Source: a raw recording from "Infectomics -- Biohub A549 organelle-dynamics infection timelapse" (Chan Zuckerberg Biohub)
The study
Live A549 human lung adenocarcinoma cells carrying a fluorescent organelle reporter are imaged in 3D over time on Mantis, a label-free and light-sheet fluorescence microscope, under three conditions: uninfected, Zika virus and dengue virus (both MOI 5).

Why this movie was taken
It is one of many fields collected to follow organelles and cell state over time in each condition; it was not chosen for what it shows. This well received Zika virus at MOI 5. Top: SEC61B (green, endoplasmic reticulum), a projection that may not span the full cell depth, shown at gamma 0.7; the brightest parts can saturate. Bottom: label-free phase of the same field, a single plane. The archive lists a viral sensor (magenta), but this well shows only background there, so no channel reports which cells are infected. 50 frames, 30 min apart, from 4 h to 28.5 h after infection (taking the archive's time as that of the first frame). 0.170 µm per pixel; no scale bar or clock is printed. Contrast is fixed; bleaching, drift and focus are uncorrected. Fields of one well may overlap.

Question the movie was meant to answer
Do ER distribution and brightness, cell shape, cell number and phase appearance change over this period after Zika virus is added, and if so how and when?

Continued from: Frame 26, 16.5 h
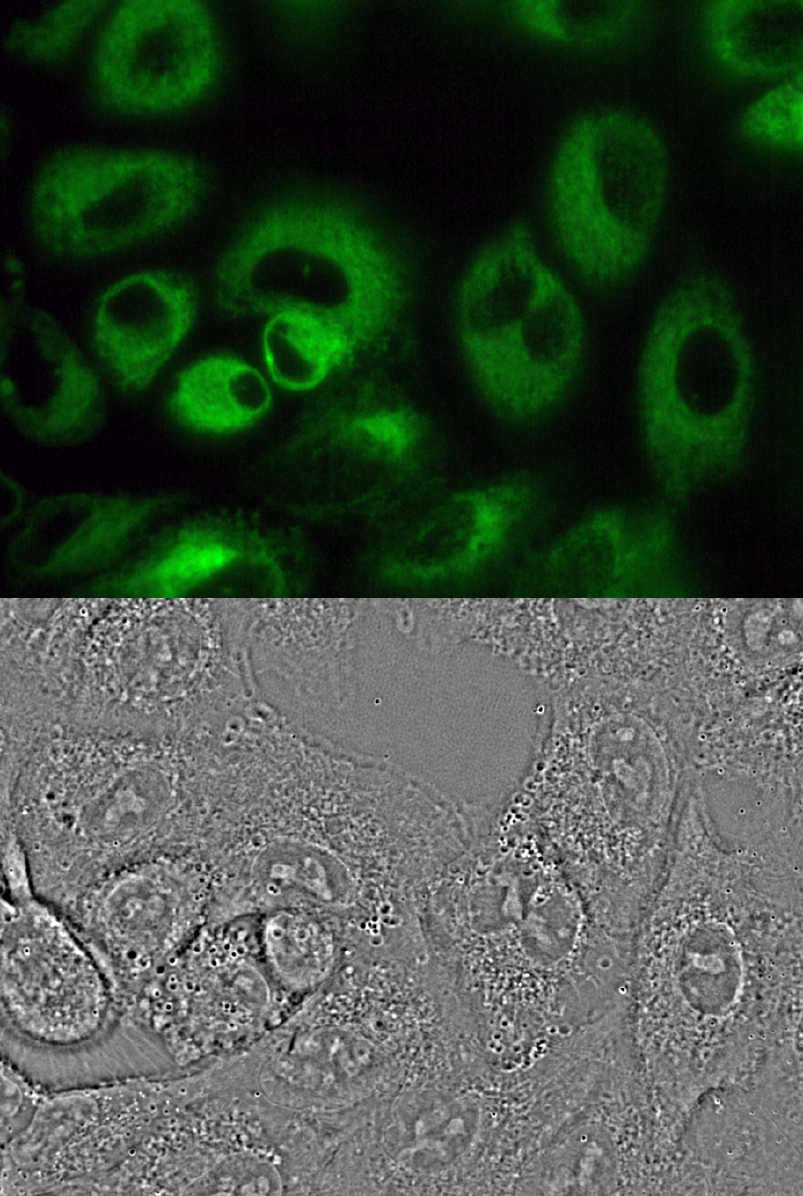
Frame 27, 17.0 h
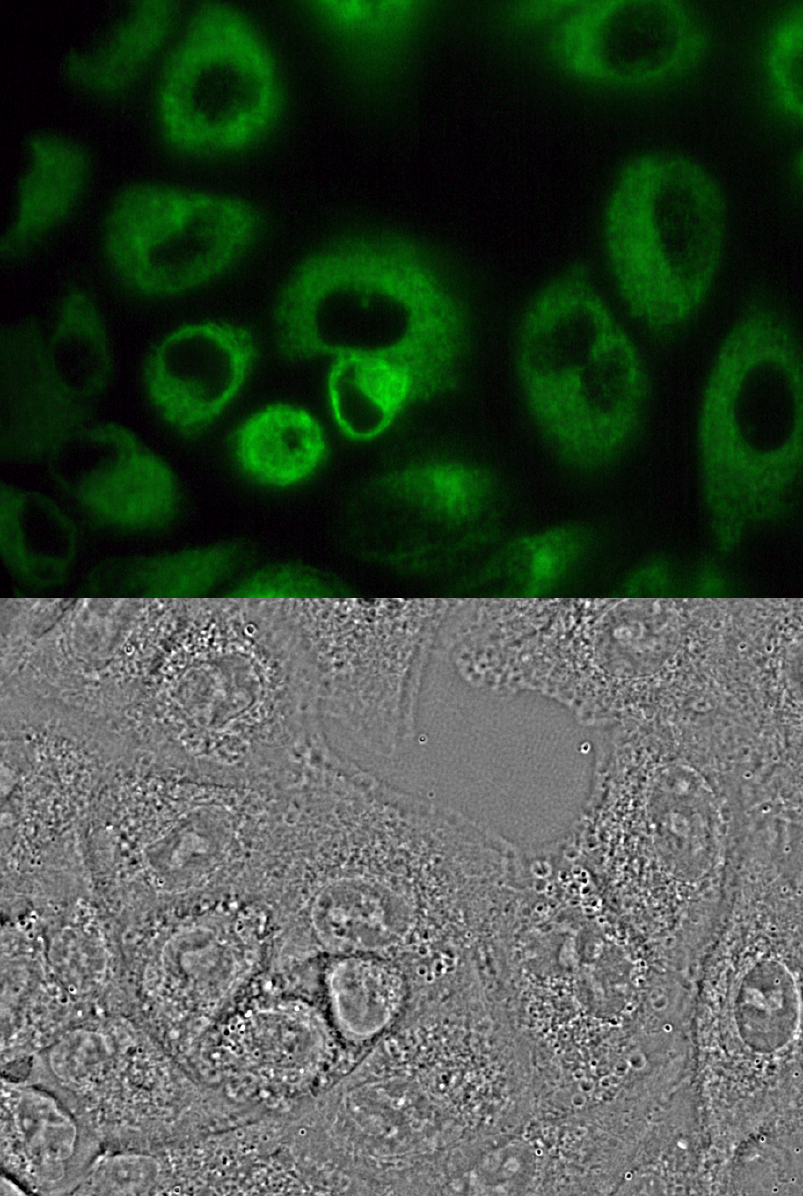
The dim cell most likely divides, so its contraction at 16.5 h was probably mitotic rounding. Within 30 min no rounded cell remains; two ER-bounded nuclei lie one above the other where a single nucleus lay at 16 h, and granular, ER-filled cytoplasm reoccupies the striated area it had exposed. The two nuclei face each other, with most ER beyond them, the arrangement earlier sister cells took, and the two cells have similarly low reporter levels. Cleavage and flattening within 30 min is fast, and the exact moment of separation falls between frames, so a neighbour sliding in after a tail retraction is not strictly excluded. Either way the recovery argues against death.

The left daughter's ER-free hollow shrinks to a small pit while phase still shows a large nucleus with nucleoli, so the ER section probably just grazes the nuclear surface; peripheral ER fades below too. Her sister stays compact and keeps the membrane line. The central nucleus loses its concavity, and its fading ER spot now lies at the upper rim, consistent with an invagination. A thin lamella appears to enter the upper gap. No Zika-like ER collapse is visible.

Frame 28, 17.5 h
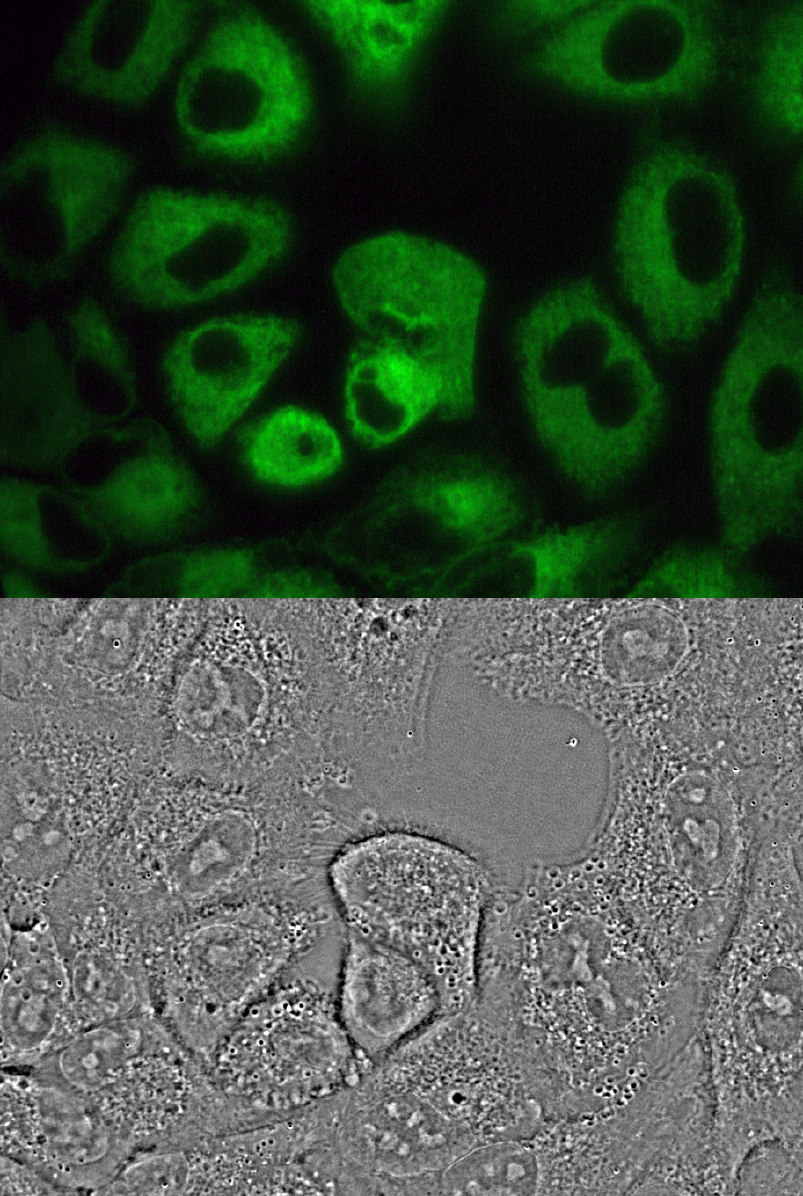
The central cell suddenly contracts, withdrawing its broad lamella into a thick, sharp-edged body about 21 by 26 µm within 30 min. Fine retraction fibres fan from its upper left edge, and bare substrate opens beside its left neighbour, so actomyosin contraction and adhesion release probably drive this. Its large nuclear hollow also disappears: ER now fills most of the body, with a jagged, bright membrane line between narrow ER-poor clefts, and phase no longer shows clear nucleoli. Early mitosis, with the envelope being dismantled, fits best, as in the dim cell an hour earlier, but a nucleus folded by contraction or moved out of the section could look similar, and early death or a viral effect is not excluded.

The left neighbour's ER tapers toward the new space, suggesting respreading. The right daughter's nucleus keeps its dividing membrane, while her sister remains compact. In the dim cell's place both probable daughters now show nucleoli, with a border between them. ER clears from many nuclei together, including both lobes of the binucleate cell, fitting a section change.

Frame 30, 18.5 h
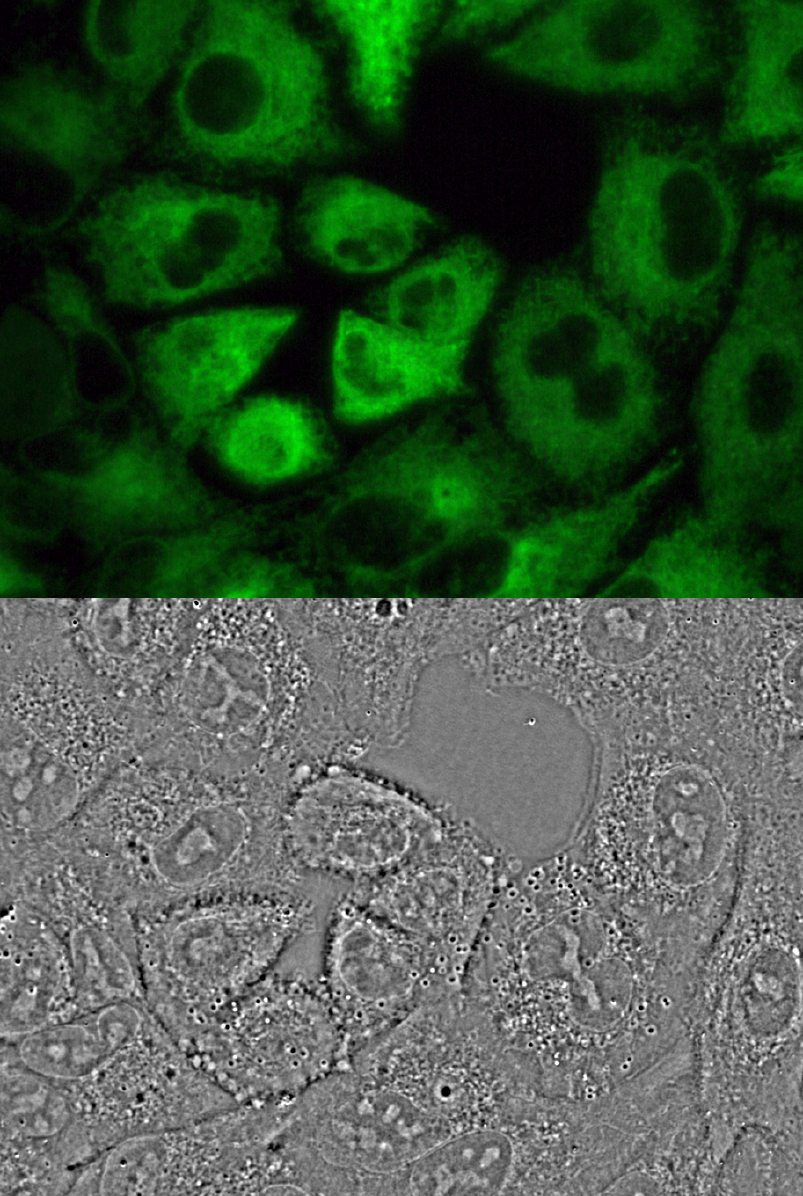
The central cell divides, so its contraction at 17.5 h was mitotic rounding, not a folded nucleus, early death or viral collapse. By 18 h it has become two bodies roughly 13 µm across, joined at a narrow neck, with retraction fibres still anchoring the upper one. A curved ER-poor slit in the lower body coincides with a crescent in phase, probably its chromosome mass. By 18.5 h both daughters have flattened and ER encloses nuclear hollows, divided by membrane lines that probably mark lobes or folds of the reforming envelope. Mitotic exit and readhesion are therefore fast, faster than the compact cell's daughters managed. This is the fifth division since Zika was added, counting the dim cell's probable one; this cell's infection status is unknown.

The earlier right-hand daughter spreads into a triangle but keeps its lobed nucleus. Her sister blebs at 18 h, then flattens her margin while staying ER-dense. In the flat cell below them, the juxtanuclear ER condenses into a compact bright spot whose dark centre matches a large granule in phase, so membrane probably wraps a droplet or lysosome there. Elsewhere, lacy ER returns as nuclei become veiled, fitting a lower section, and no ER collapse or death is evident.

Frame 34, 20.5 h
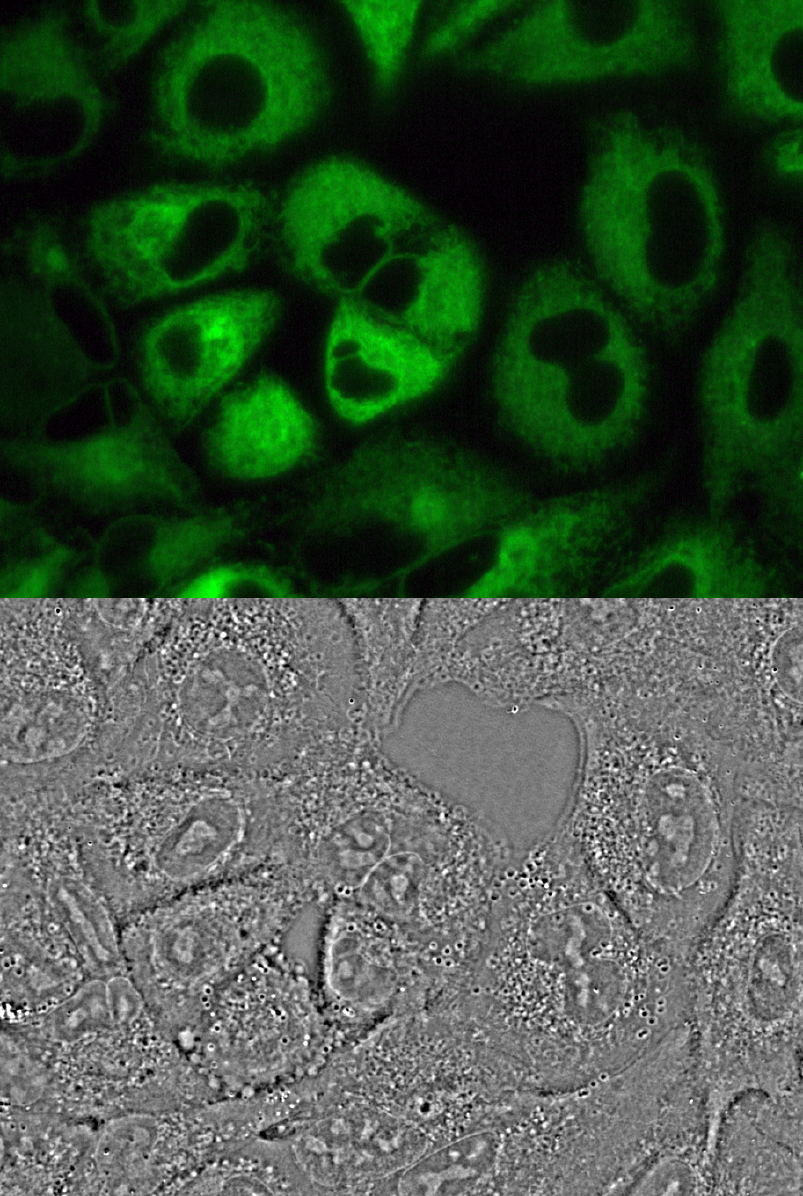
The central cell's daughters flatten and rebuild interphase nuclei, the main change in this interval. By 19 h both have spread and their nuclei shift to the facing sides, with most ER beyond them. At 19.5 h two envelopes run side by side, and by 20.5 h larger ER-free nuclei sit almost in contact, with clear nucleoli in phase. At least three divisions here have now given this arrangement, perhaps because the centrosome and much of the ER remain toward the old spindle poles. The cell border between these nuclei is no longer resolvable; the daughters were separate at 18.5 h, so tight apposition is likeliest, but cleavage regression into a binucleate cell is possible.

The older right-hand daughter keeps its partitioned nucleus, now a small compartment beside a larger one, favouring a persistent lobe or micronucleus over a passing fold. Her sister stays ER-dense and thick, with a knobbly margin.

The lower daughter of the first division gathers bright, coarse ER on one side of her nucleus by 20–20.5 h, and the flat cell keeps its compact ER spot. Perinuclear ER masses of this kind host Zika replication in other cells from about 16 h [PMC10754076], but nothing here marks virus. Many nuclei clear together as lacy ER fades, fitting a higher section. No death or field-wide ER collapse is evident.

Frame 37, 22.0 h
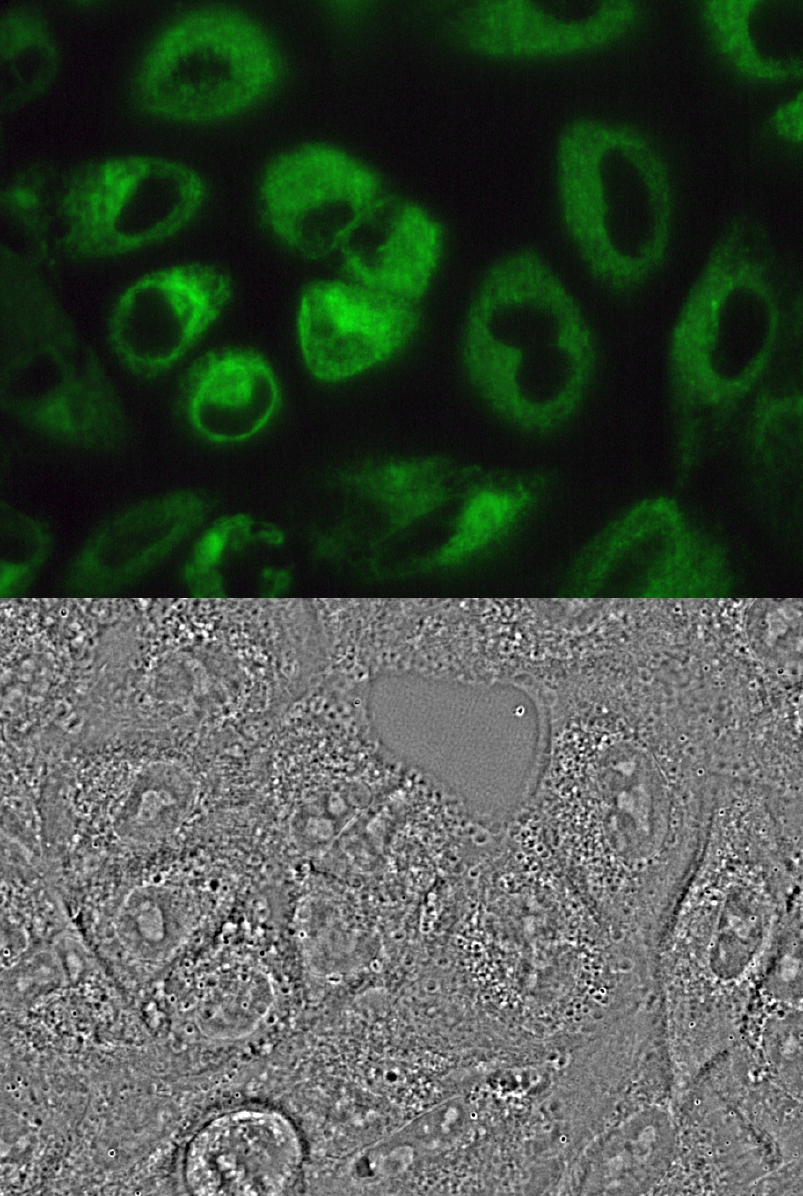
Cells are still entering division while an earlier daughter completes its spreading. At the upper left edge, a spread cell rounds by 21 h and is replaced by flattened, ER-bounded bodies by 21.5 h, probably a sixth division, though drift carries it partly out of view. A cell at the lower edge is a sharp-edged sphere about 19 µm across by 22 h; its ER forms bright, curved profiles around large clear pockets. Mitosis is likely, but early death or virus-linked vacuolation remains possible.

The compact daughter flattens against its sister, closing the gap between them. Its crescent-shaped nucleus emerges around a dense ER mass while its sister's nucleus becomes veiled, fitting a rising section and a high-lying nucleus. The left neighbour, from the first division, also shows thick, bright ER strands packed beside its nucleus. Zika concentrates ER into such perinuclear masses in other work [PMC10754076], so these are candidate viral remodelling, but post-mitotic ER or a normal centrosomal ER cluster could look similar.

A notch now separates the central daughters' ER, arguing against cleavage regression.

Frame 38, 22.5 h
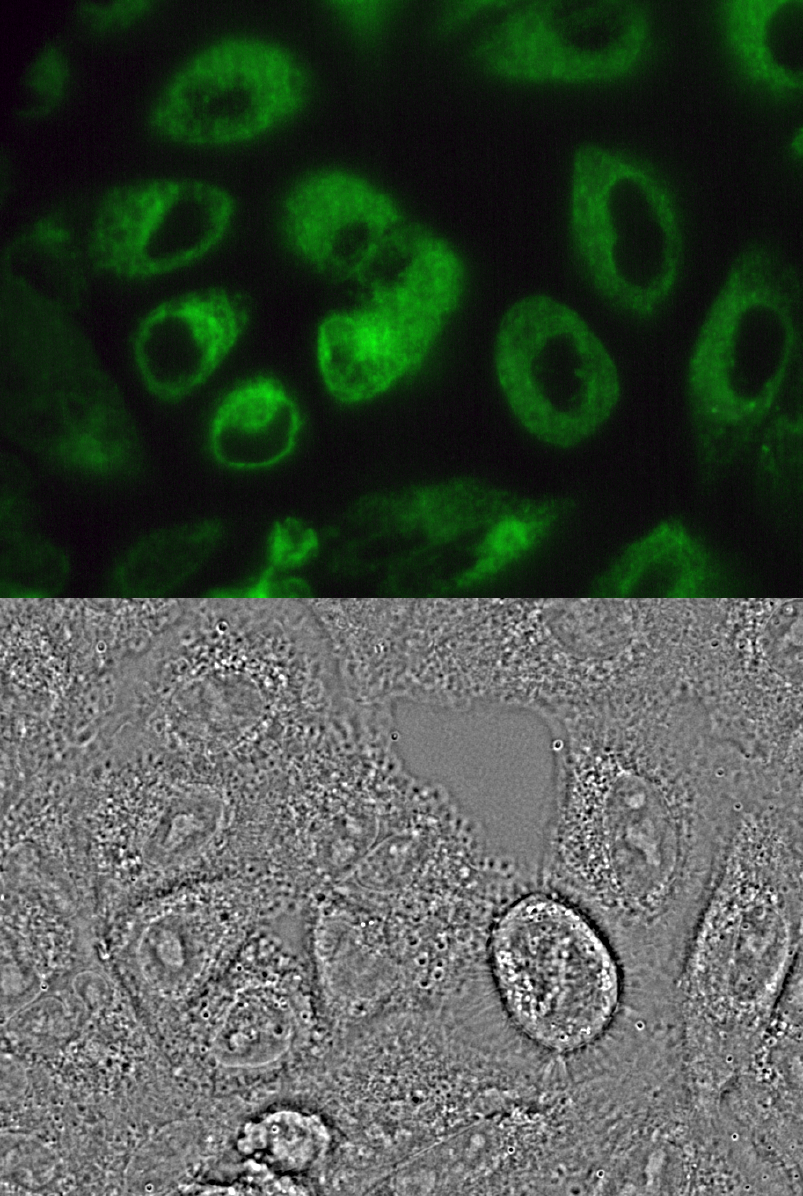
The binucleate or lobed cell right of the central cluster contracts abruptly, most likely entering mitosis. Within 30 min it trades a broad, granular spread for a sharp-edged oval about 20 by 25 µm, with retraction fibres radiating over the substrate it vacated. Its two rounded ER-free lobes give way to one ragged central clearing ringed by broad ER, and phase no longer shows clear nucleoli. If it is binucleate, both nuclei may be entering mitosis together, as their shared cytoplasm would favour. No chromosome plate is clear, so contraction around an intact lobed nucleus remains possible.

The lower-edge sphere becomes a knobbly body with folded, dense ER, joined by a narrow ER strand to material at the edge. Late cleavage with blebbing would look like this, but so would apoptotic fragmentation; no reformed nucleus is visible to settle it.

The compact daughter keeps its crescent nucleus around the juxtanuclear ER mass, so that arrangement persists, without identifying its cause.

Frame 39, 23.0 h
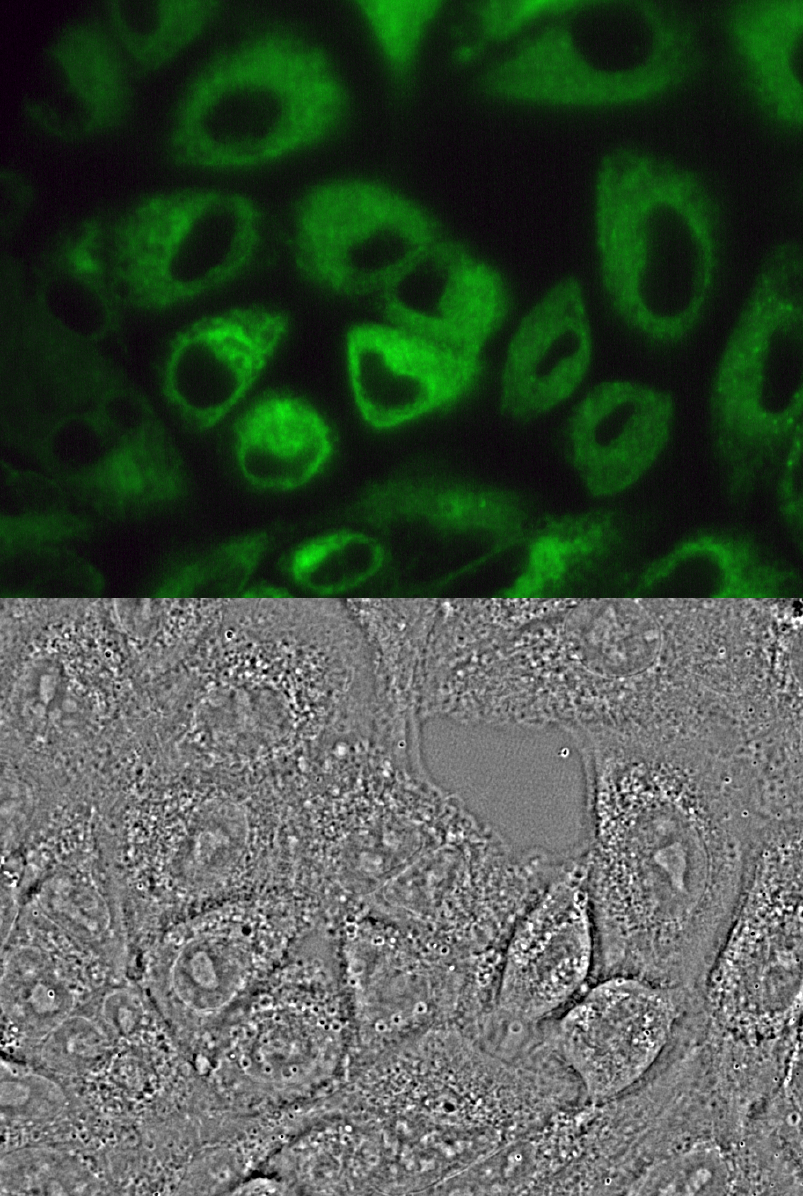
The binucleate or lobed cell divides, so its contraction at 22.5 h was mitotic rounding. Within 30 min its ragged clearing has given way to two separate daughters, already tapering or flattening at their edges. Each has one narrow ER-bounded hollow, about 9–10 by 3–4 µm, lying roughly across the division axis. That is the shape expected when an envelope closes around a compact anaphase chromosome plate, before the nucleus swells. If the mother was binucleate, both chromosome sets probably shared one spindle, leaving one larger nucleus per daughter; a single lobed nucleus would give the same outcome.

The lower-edge body now has an oval ER-bounded nucleus and flattened cytoplasm, favouring completed division over apoptosis or vacuolation.

The older right-hand daughter's nucleus reappears as one deeply notched hollow, making its partition more likely an infold than the separate compartment or micronucleus suggested earlier. Many nuclei clear together, fitting a section change. Division continues without ER collapse, though infection status remains unknown.

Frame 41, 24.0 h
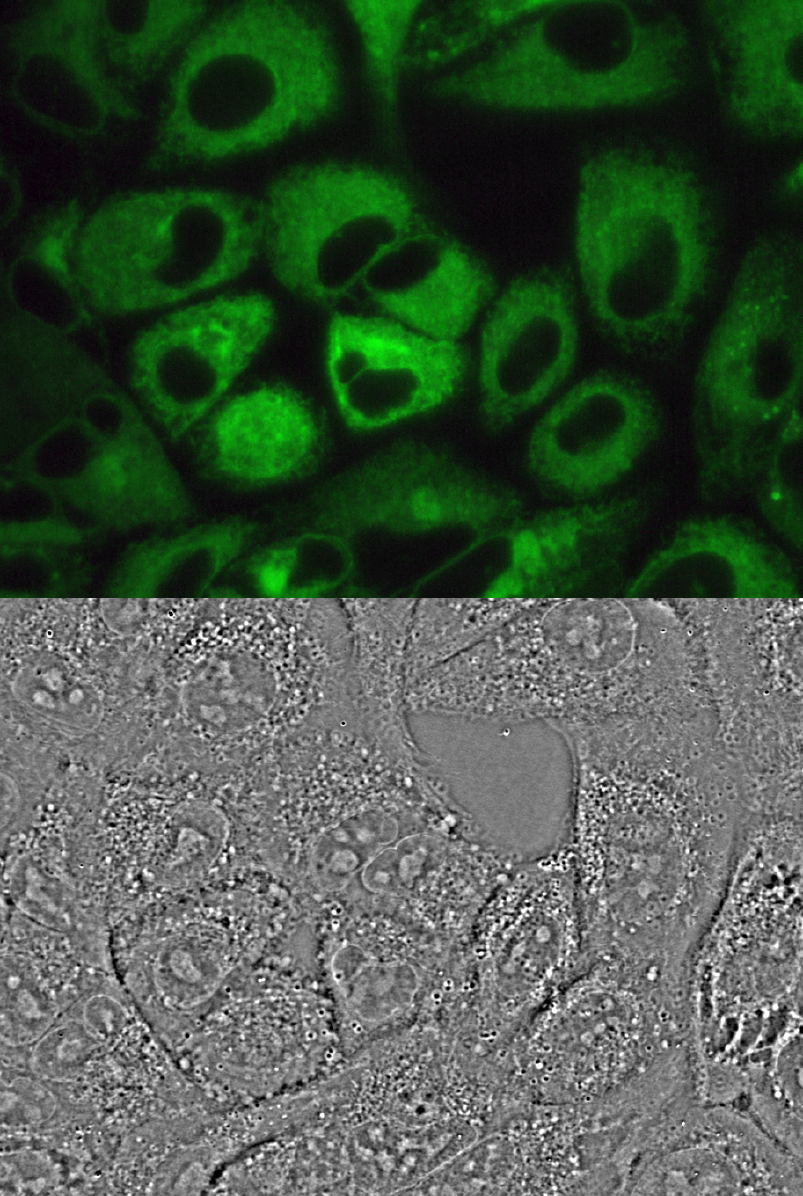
The two newest daughters, beside the central cluster, leave mitosis quickly and rebuild interphase nuclei. Their narrow, ER-bounded slits swell within 30 min to ovals about 12 by 6–7 µm, and by 24 h the upper nucleus reaches roughly 15 by 7 µm, while their sharp margins flatten and a nucleolus appears in the upper one. Nuclear import and chromatin decondensation, with ER supplying envelope membrane, probably drive this; a section change may add to it.

The compact daughter's crescent nucleus disappears under ER by 24 h as lacy peripheral ER returns across the field, so a lower section passing beneath a high-lying nucleus fits better than a newly growing ER mass. Her sister's nucleus is again divided by a membrane line, and phase shows two matching lobes, probably joined at another height.

At the right edge, a cell develops large dark compartments divided by bright walls in phase from 23.5 h, filling its lower end by 24 h, while bright ER puncta, already present at 23 h, persist in its spread ER. Swollen vacuoles fit best, possibly ER-derived, as Zika can induce in other cells [PMC6971992]; folded or ruffled membrane is the alternative, and its nucleus still looks intact.

